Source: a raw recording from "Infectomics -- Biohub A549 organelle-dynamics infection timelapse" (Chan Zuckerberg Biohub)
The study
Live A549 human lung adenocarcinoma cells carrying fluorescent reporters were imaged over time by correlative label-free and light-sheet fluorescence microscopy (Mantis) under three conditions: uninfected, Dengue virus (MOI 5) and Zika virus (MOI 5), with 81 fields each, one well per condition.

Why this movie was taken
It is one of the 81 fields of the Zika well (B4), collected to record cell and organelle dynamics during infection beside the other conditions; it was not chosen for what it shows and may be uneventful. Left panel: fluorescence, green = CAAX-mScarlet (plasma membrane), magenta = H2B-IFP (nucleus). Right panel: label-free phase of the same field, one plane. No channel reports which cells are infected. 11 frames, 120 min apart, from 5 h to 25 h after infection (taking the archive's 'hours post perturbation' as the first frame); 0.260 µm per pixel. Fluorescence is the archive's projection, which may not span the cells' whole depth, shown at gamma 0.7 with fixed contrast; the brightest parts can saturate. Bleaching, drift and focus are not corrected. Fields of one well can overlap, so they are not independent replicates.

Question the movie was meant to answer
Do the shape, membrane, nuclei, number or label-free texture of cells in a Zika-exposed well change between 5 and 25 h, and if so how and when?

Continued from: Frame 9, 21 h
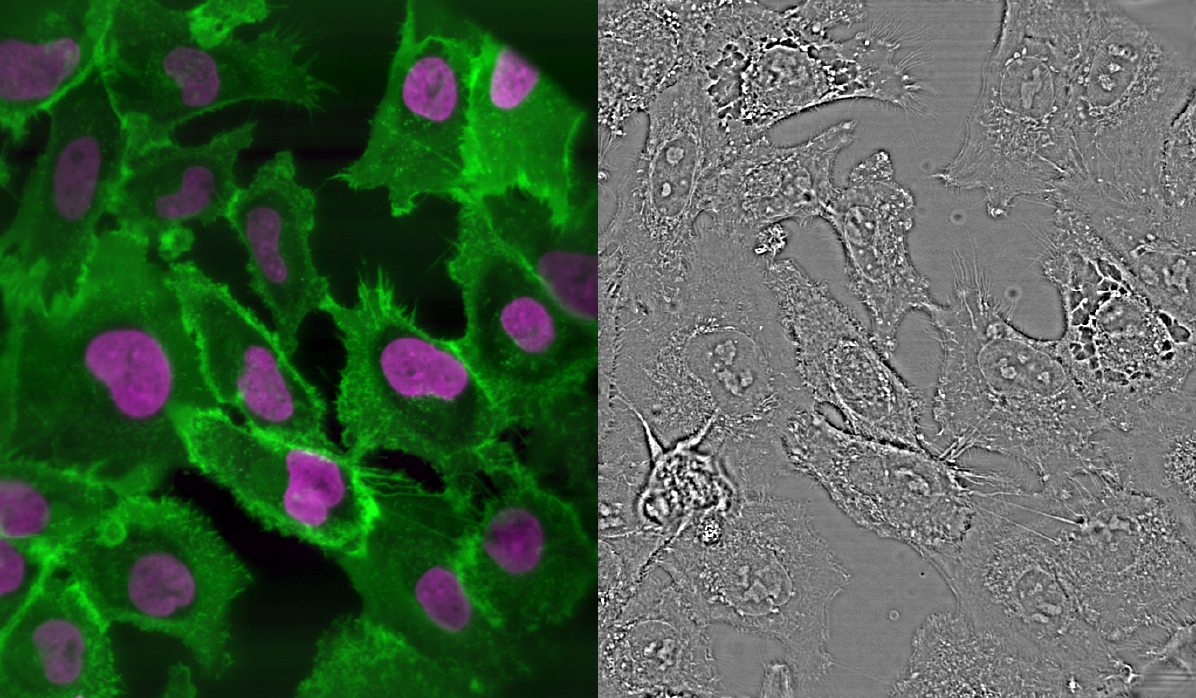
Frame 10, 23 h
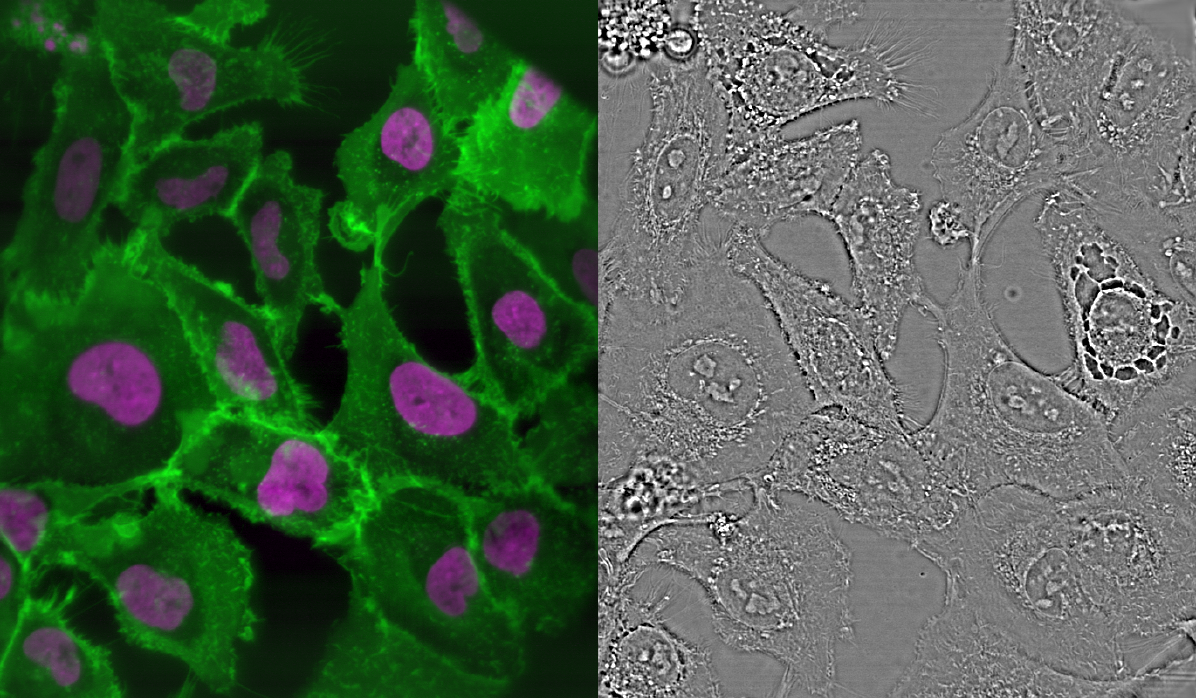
A cell in the top-left corner has now died, most likely by apoptosis. Where an intact, indented nucleus lay at 21 h, H2B is scattered in small clumps and the phase image shows a shrunken, granular mass with round blebs. This is the clearest death so far.

The polygonal cell's dense bodies have become larger, smoother compartments encircling its intact nucleus, so I now favour vacuolation over lipid. CAAX does not outline them, so plasma-membrane origin is less likely; swollen ER is one candidate, since ER-derived vacuoles precede paraptosis-like death in other Zika-infected cells (reviewed in PMC6971992). The top cell's vacuoles persist without clear growth. Both changes fit infection, but neither proves it.

Neighbours keep migrating. The bright-H2B cell has stretched a long process to the upper-right cell, meeting it at a CAAX-rich strand, and its nucleus is smoother. The daughters now share a CAAX-rich border, but their nuclei remain curved, so recent decondensation alone may not explain that shape. The left-hand mass has blurred in phase and shows no intact nucleus, in keeping with the remains of a dead cell lifted off the focal plane.

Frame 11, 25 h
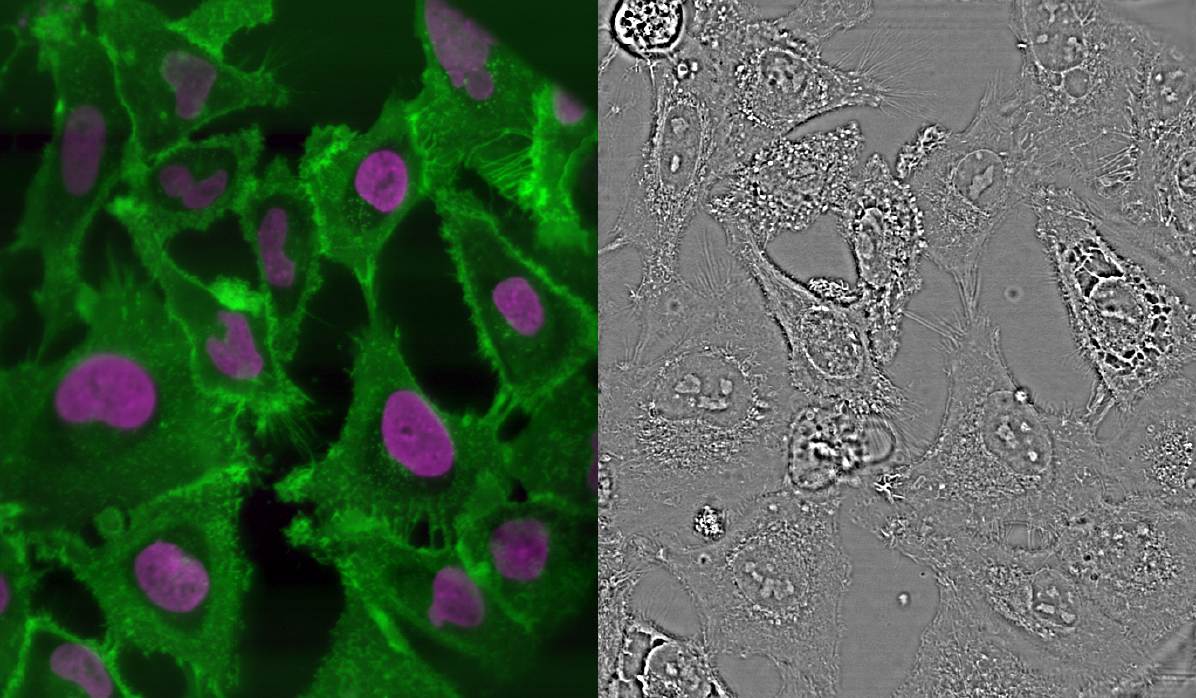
The cell with the lobed nucleus, just below the tapered cell, has lost its spread footprint. Its H2B is absent, open space has replaced much of its body, and a rounded, vesicle-rich mass with a clear bleb lies nearby in phase. Death or detachment is likely. Mitotic rounding fits less well, since the rounded mitotic cell at 5 h kept bright chromatin in the projection. The left-hand mass has gone from its place, so the rounded mass could be that one, displaced. The corner death has condensed into a round, granular body with only weak H2B remnants.

The polygonal cell keeps its vacuoles, now flatter and more irregular, around an intact nucleus. A lower-left cell shows larger dark-rimmed compartments beside its indented nucleus, while the top cell's have largely dispersed in this phase plane, so vacuolation may be partly reversible. The daughters look coarser and ragged-edged, their nuclei still bent; the tapered cell's nucleus is deeply notched beside a new CAAX-rich ruffle.

Across the movie, migration and division continue, with vacuolation and death appearing from about 19 h in a minority of cells. Three uninfected fields show neither clear death nor persistent rings of such compartments up to 25 h, so the late changes fit Zika better than routine culture. Causation still needs more fields, replicate wells and an infection marker.

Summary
A549 cells form a loose sheet in which actin-driven protrusion, adhesion turnover and division keep rearranging neighbours. CAAX-mScarlet marks ruffles, fibres and contacts, H2B marks chromatin, and phase shows nucleoli and cytoplasmic bodies. From 5 to 17 h the sheet mainly migrated. A mitotic cell at 5 h had probably divided by 7 h, contacts repeatedly formed and broke, and between 13 and 17 h a bright-H2B cell, probably from outside the field, pushed between two neighbours. Droplets appeared only transiently.

At 19 h several cells drew in their edges, the dim cell entered mitosis, and two daughters lay in its place by 21 h. Meanwhile, dense perinuclear bodies gathered in the polygonal and top cells. The polygonal cell's bodies became vacuole-like and persisted to 25 h around an intact nucleus, whereas the top cell's largely dispersed. A left-edge cell probably died by 19 h, its nucleus replaced by a blebbed mass with H2B specks. A corner cell died by 23 h, probably by apoptosis, and another lost its footprint and visible H2B by 25 h, probably through death or detachment. Most cells stayed attached with intact nuclei.

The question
This movie answers partly. Shape and membrane change throughout (for example 5, 11, 15 and 19 h), mostly as expected of migration; one uninfected field shows a similar retraction at 23 h, closing by 25 h. Label-free texture changes in a minority of cells: large perinuclear compartments begin at 19 h, are clear from 21 to 25 h, and appear in a lower-left cell by 25 h. Nuclei mostly stay intact. Several are indented late, but uninfected A549 nuclei are often indented too, so this cannot be read as viral. One death is fairly clear at 23 h, with probable ones at 19 and 25 h. Number shows no collapse, but cells cross the field edges, so net growth cannot be judged.

Three uninfected fields show no clear death and no persistent vacuole rings, while two other Zika fields contain dying cells by 19 to 21 h but no comparable rings. Late death thus fits Zika, and the rings are so far seen only here. Each condition is one well, no marker reports infection, and in other work wild-type A549 survived low-dose Zika for six days (PMC7349056), so cause remains open.

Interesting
1. Vacuolation differs between cells: the polygonal cell's compartments persist from 19 to 25 h, while the top cell's largely disperse. Swollen ER with varying recovery is possible, since Zika can induce ER-derived vacuoles in other cells (PMC6971992), as are endolysosomes or lipid. I am confident of the structures, but not of their identity. ER, LAMP1 and neutral-lipid markers, with NS4B or dsRNA staining of the same cells, would test this.

2. Both daughters of the dim cell keep bent nuclei from 21 to 25 h, and their cytoplasm looks coarser at 25 h. In other work, about 80% of Zika-infected A549 cells cluster replication vesicles on one side of the nucleus by 24 h, with a microtubule cage around both (PMC13288479). That could dent a nucleus, but crowding, the centrosome or slow post-mitotic reshaping could too. I am confident of the shape, but not the cause. Compare time since division across conditions, with lamin, tubulin and dsRNA staining.

3. The bright-H2B cell's CAAX puncta moved ahead of its nucleus as its front turned (13–15 h) and its body advanced (by 17 h). Endosomes or Golgi may reorient during intercalation. I am moderately sure of the shift, which rests on one cell. Golgi and centrosome reporters at minute intervals could establish the order.

